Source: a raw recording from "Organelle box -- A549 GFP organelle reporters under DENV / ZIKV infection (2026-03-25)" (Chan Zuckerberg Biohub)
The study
Live human lung adenocarcinoma A549 cells, each well carrying one GFP-tagged organelle marker, are imaged in 3D every 6 h on a spinning-disk confocal, in two uninfected wells, one Dengue-virus well and one Zika-virus well.

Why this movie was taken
It is one field of uninfected control well A1, one of 18 uninfected fields with this marker, collected for comparison with infected wells. It was not chosen for any event and may be uneventful. Left panel: GFP-tagged NPM1, a nucleolus marker, as the archive's maximum projection, which may not span the cells' whole depth; shown reduced in size with gamma 0.7 and fixed contrast, so the brightest parts can saturate. Right panel: label-free phase of the same field, one plane, reconstructed from brightfield. Scale 0.353 µm per pixel. There are only 4 frames, at 0, 6, 12 and 18 h after the first frame, so cells can move, divide or detach unseen between them. Bleaching, drift and focus are not corrected. No channel reports infection, and the virtual-stain channels are not shown.

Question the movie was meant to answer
Without added virus, what do the NPM1-GFP signal and the cells look like over 18 h, and does either change?

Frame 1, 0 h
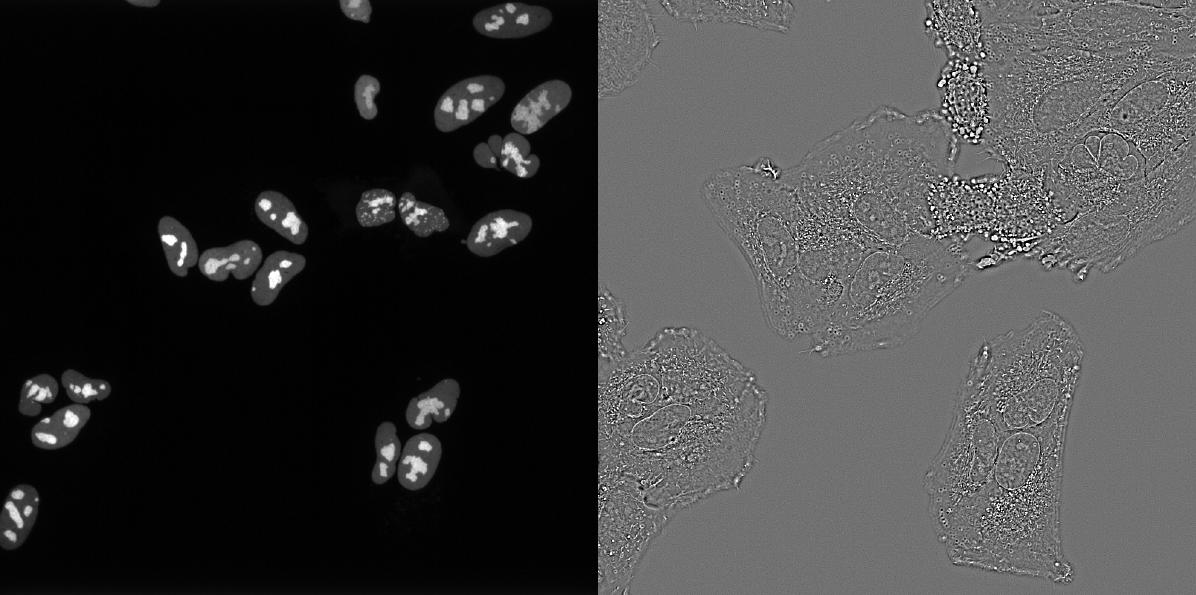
These A549 lung carcinoma cells carry GFP on NPM1, an abundant protein of the nucleolus's granular component, where ribosomal subunits are assembled. From other work, NPM1 helps hold this condensate together while exchanging with a nucleoplasmic pool; nucleoli disassemble in mitosis and rebuild around active rDNA, and stress shifts NPM1 into the nucleoplasm (PMC5133708). This uninfected well tests how much nucleoli and cells vary over 18 h without added virus.

Most cells are in interphase with assembled nucleoli: NPM1 fills one to several irregular bodies per nucleus, mostly three to six times brighter than the nucleoplasmic pool, and phase shows flat, spread cells in small islands.

One adjacent pair of nuclei differs. Both hold elongated nucleoli plus many small NPM1 foci, with faint signal in the surrounding cytoplasm. They are probably sisters in early G1, whose prenucleolar bodies have yet to merge into nucleoli, and their compact, granule-rich cells have not flattened.

Compactness alone does not produce that pattern. A similarly granular neighbour with a small, bent nucleus has no foci; instead its NPM1 is shared more evenly, with a nucleoplasm about 1.5 times brighter than usual and a nucleolus only about twice as bright as that. Its total is ordinary, so NPM1 is redistributed rather than missing, perhaps through stress or low ribosome production.

Another nucleus is deeply lobed, with NPM1 bodies concentrated in its larger part, perhaps the legacy of faulty chromosome segregation in this aneuploid line. No cell is visibly in mitosis.

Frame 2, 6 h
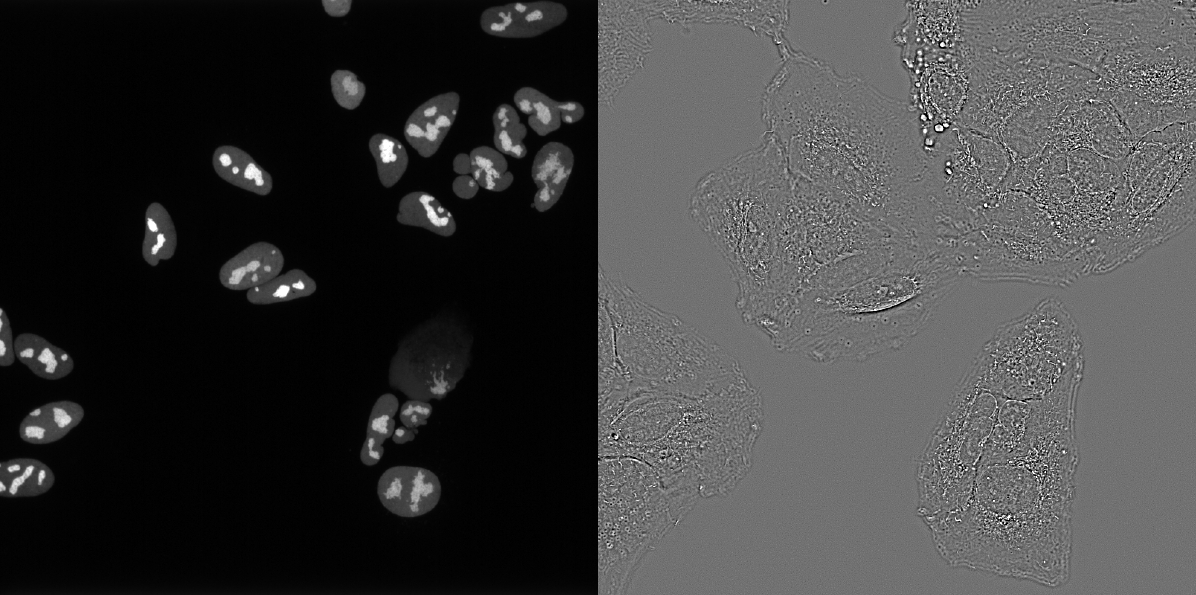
The probable sister cells have finished rebuilding their nucleoli. The nuclei nearest their old position are slightly larger, their scattered NPM1 foci have given way to large compact nucleoli, and cytoplasmic NPM1 is back at its neighbours' level. The granule-rich region around them has flattened into spread cytoplasm. If these are the same pair, this recovery supports early G1 and weakens stress.

In the lower island, one of three cells has probably just divided, with unequal results. Where its indented nucleus was, one cell now holds a small nucleus with fragments, while its likely sister holds NPM1 throughout its body, with a bright branched cluster and no bounded nucleus in either NPM1 or phase. The other two nuclei are still present, so these two cells most simply share that parent. The dispersed cell is not in ordinary metaphase: it is spread, and dividing cells in other uninfected fields have evenly dispersed NPM1 with a dark chromosome plate. Its envelope has probably failed to reform after a faulty division, or has ruptured since; the branches may be nucleolar protein left on chromatin, but nothing here marks DNA or envelope.

The island's third, lowest nucleus has rounded and enlarged by about 40% in projected area, perhaps while preparing to divide.

The deeply lobed nucleus persists with intact nucleoli, so its shape is not progressing apoptosis. Two irregular nuclei beside it are new, by division or migration.

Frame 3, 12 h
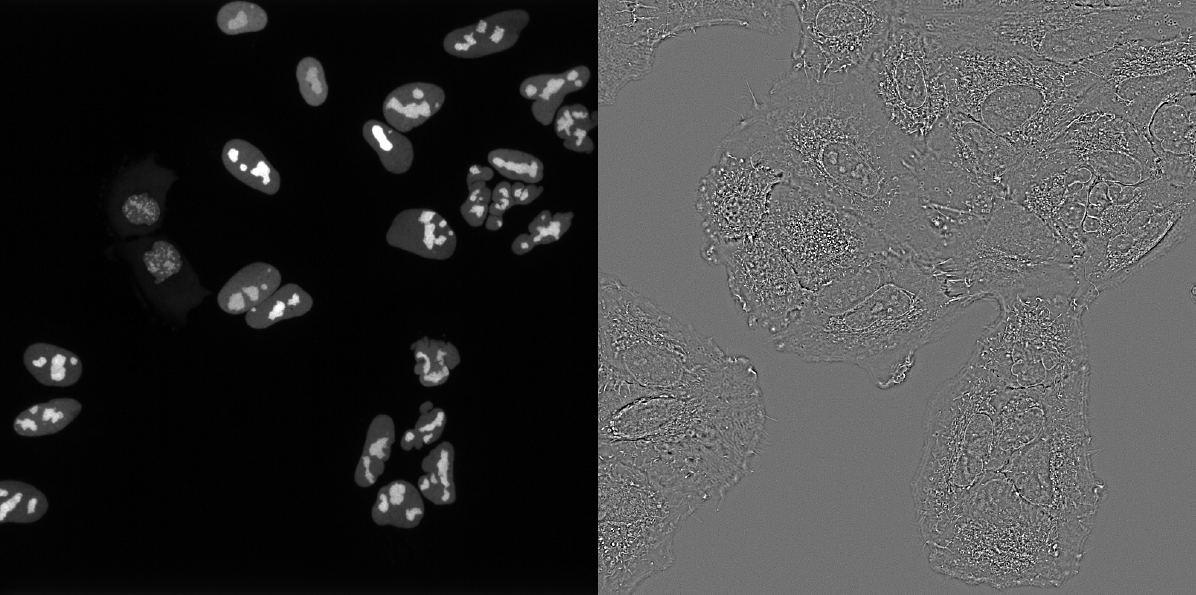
One cell in the left part of the central island has probably divided since 6 h. Its single nucleus has been replaced by two rounder ones in compact, granule-rich cells, each holding many small NPM1 foci with diffuse signal in the cytoplasm. Repeating the 0 h pattern where one nucleus stood before strengthens the early G1 reading: NPM1 is still being re-imported and gathered into nucleoli. With brighter cytoplasm than the 0 h pair and no large nucleoli yet, these sisters are probably earlier in the process.

In the lower island, the large round nucleus has been replaced by two of about two-thirds its area, side by side with a cell border between them. This is probably another division, and both daughters already hold compact nucleoli with no cytoplasmic NPM1, so here reassembly succeeded within 6 h. The cell with dispersed NPM1 has apparently rebuilt a nucleus: a ragged, many-lobed one with curved nucleoli lies near its position, without visible cytoplasmic signal. The dispersal was therefore neither permanent nor, so far, lethal; delayed reassembly after a faulty mitosis or a repaired rupture could both explain it.

Near the deeply lobed nucleus's old place are two clusters of small lobes, most holding nucleoli. They may be its daughters after missegregation, but identities are uncertain.

Some interphase nucleoli look more continuous; one lumpy body is now a smooth rod, as expected for coalescing condensates, though nuclear rotation could contribute. The lower island has grown to meet its neighbour.

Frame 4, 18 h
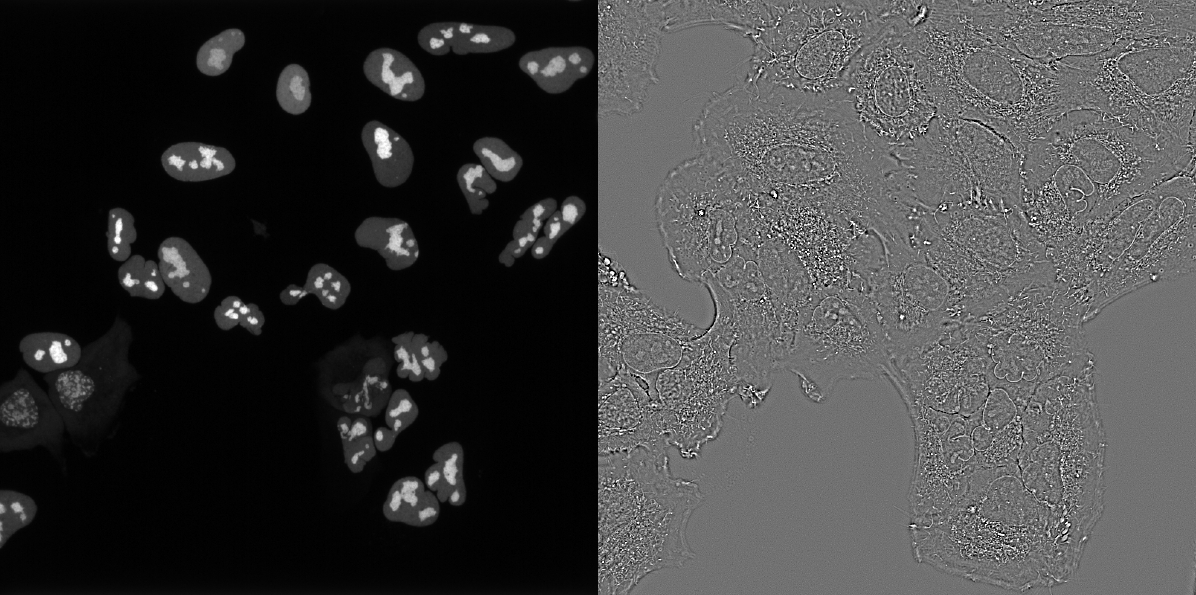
The early-G1 reading is now stronger. Where the two focus-filled sisters sat at the left of the central island, there are two nuclei, at least one lobed, with compact, bright NPM1 bodies and no visible cytoplasmic signal, so nucleolar assembly and re-import probably finished within 6 h. In the left island, two focus-filled nuclei with clear cytoplasmic NPM1 replace one interphase nucleus, another probable division. A brightly labelled cell in the central island may also have divided: two nuclei near its old place are misshapen, one tethered to a small lobe by a narrow neck, suggesting missegregation.

In the lower island, the elongated nucleus that had been stable since 0 h is gone. In its place are a cell with branched NPM1, cytoplasmic signal and faint nuclear lobes, and just below it a ragged nucleus that retains NPM1, with only a trace in its cytoplasm. These are probably sisters from a fresh division, repeating the 6 h outcome in a second lineage: one daughter retains NPM1 in its nucleus and the other does not. In the left-island pair, by contrast, both sisters are at the same stage. The asymmetry favours failed or delayed envelope reassembly, or rupture soon after, over ordinary mitotic exit. The nucleus rebuilt by 12 h is still ragged and still retains its NPM1, so that recovery has held.

The left and central islands have spread into contact. Without added virus, most nucleoli stay intact, while division and irregular nuclei create substantial cell-to-cell variation.

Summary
NPM1 concentrates in the granular component of nucleoli while exchanging with a nucleoplasmic pool. Nucleoli are known to disassemble in mitosis and rebuild as NPM1 re-enters daughter nuclei and small foci coalesce.

Most cells kept assembled nucleoli throughout. Paired nuclei with many small foci and cytoplasmic NPM1, probably early-G1 sisters, appeared at 0 h in the central cluster, at 12 h in the left of the central island and at 18 h in the left island. Near the first two pairs' positions, compact nucleoli were present by the next frame, so rebuilding probably took under 6 h. Mitosis itself was never clearly caught.

The lower island went from three cells to six, most simply by one division of each founder. One division gave two daughters with compact nucleoli by 12 h. The other two, seen at 6 and 18 h, each left a ragged or fragmented nucleus beside a cell with NPM1 spread through its body. By 12 h the first such cell had apparently rebuilt a nucleus, ragged but retaining NPM1. Meanwhile the spreading islands came into contact.

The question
The movie answers this partly. Without added virus, most cells at 0, 6, 12 and 18 h carry one to several bright nucleolar bodies over a dimmer nucleoplasm, with no field-wide loss or redistribution of NPM1; typical nucleolar signal ends about a tenth lower, which bleaching, focus or newly divided cells could explain. Individual cells do differ: focus-filled nuclei at 0, 12 and 18 h, dispersed NPM1 at 6 and 18 h, and two compact cells whose NPM1 stays unusually nucleoplasmic. Most cells remain attached and spread, islands expand, and visible nuclei rise from roughly 21 to 27, although migration across the field edges contributes. None of fragmented nucleoli, cytoplasmic NPM1 or a bright nucleoplasm would therefore indicate infection by itself. Six-hour gaps leave lineages uncertain, saturation limits the brightest nucleoli, and one field cannot set the control range.

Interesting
1. Cytoplasm-wide NPM1 with a branched remnant appears in one of two probable sisters in the lower island, at 6 h and in another lineage at 18 h. Dividing cells in other uninfected fields look different, with even NPM1 and a dark chromosome plate. I am moderately sure that compartmentalisation failed around or after division, but not whether the envelope never closed or later ruptured. Imaging every few minutes with an NLS reporter, a chromatin marker and BAF or lamin would separate these.

2. Irregular nuclei are common without virus and clearest in probable daughters: every nucleus in the lower island is indented, lobed or ragged by 18 h, and an early-G1 pair that was round at 12 h seems to become at least partly lobed. Across the field, clearly indented nuclei go from about a fifth to a third, but other uninfected fields show no consistent rise. Missegregation, lamina weakness, crowding or light damage could contribute; nuclei are in any case known to deform from a rounded post-mitotic shape (PMC10308086). Tracked H2B and lamin imaging, compared with unilluminated wells, would test this.

3. Nucleolar brightness differs at least twofold between interphase nuclei. Two compact, granule-rich cells have nucleoplasm about 1.5 times brighter than usual and nucleoli only about twice as bright as that, against three- to sixfold in most cells. Their average nuclear signal is ordinary, so this is redistribution rather than lower expression, and the one fully in view keeps it for all 18 h. Similar cells occur in the other uninfected well. NPM1 leaving nucleoli is a known stress hallmark (PMC5133708), but low ribosome production, quiescence or the cells' thickness could also explain it. Nascent-rRNA, p53 and proliferation markers, with whole-volume measurement, would distinguish them.

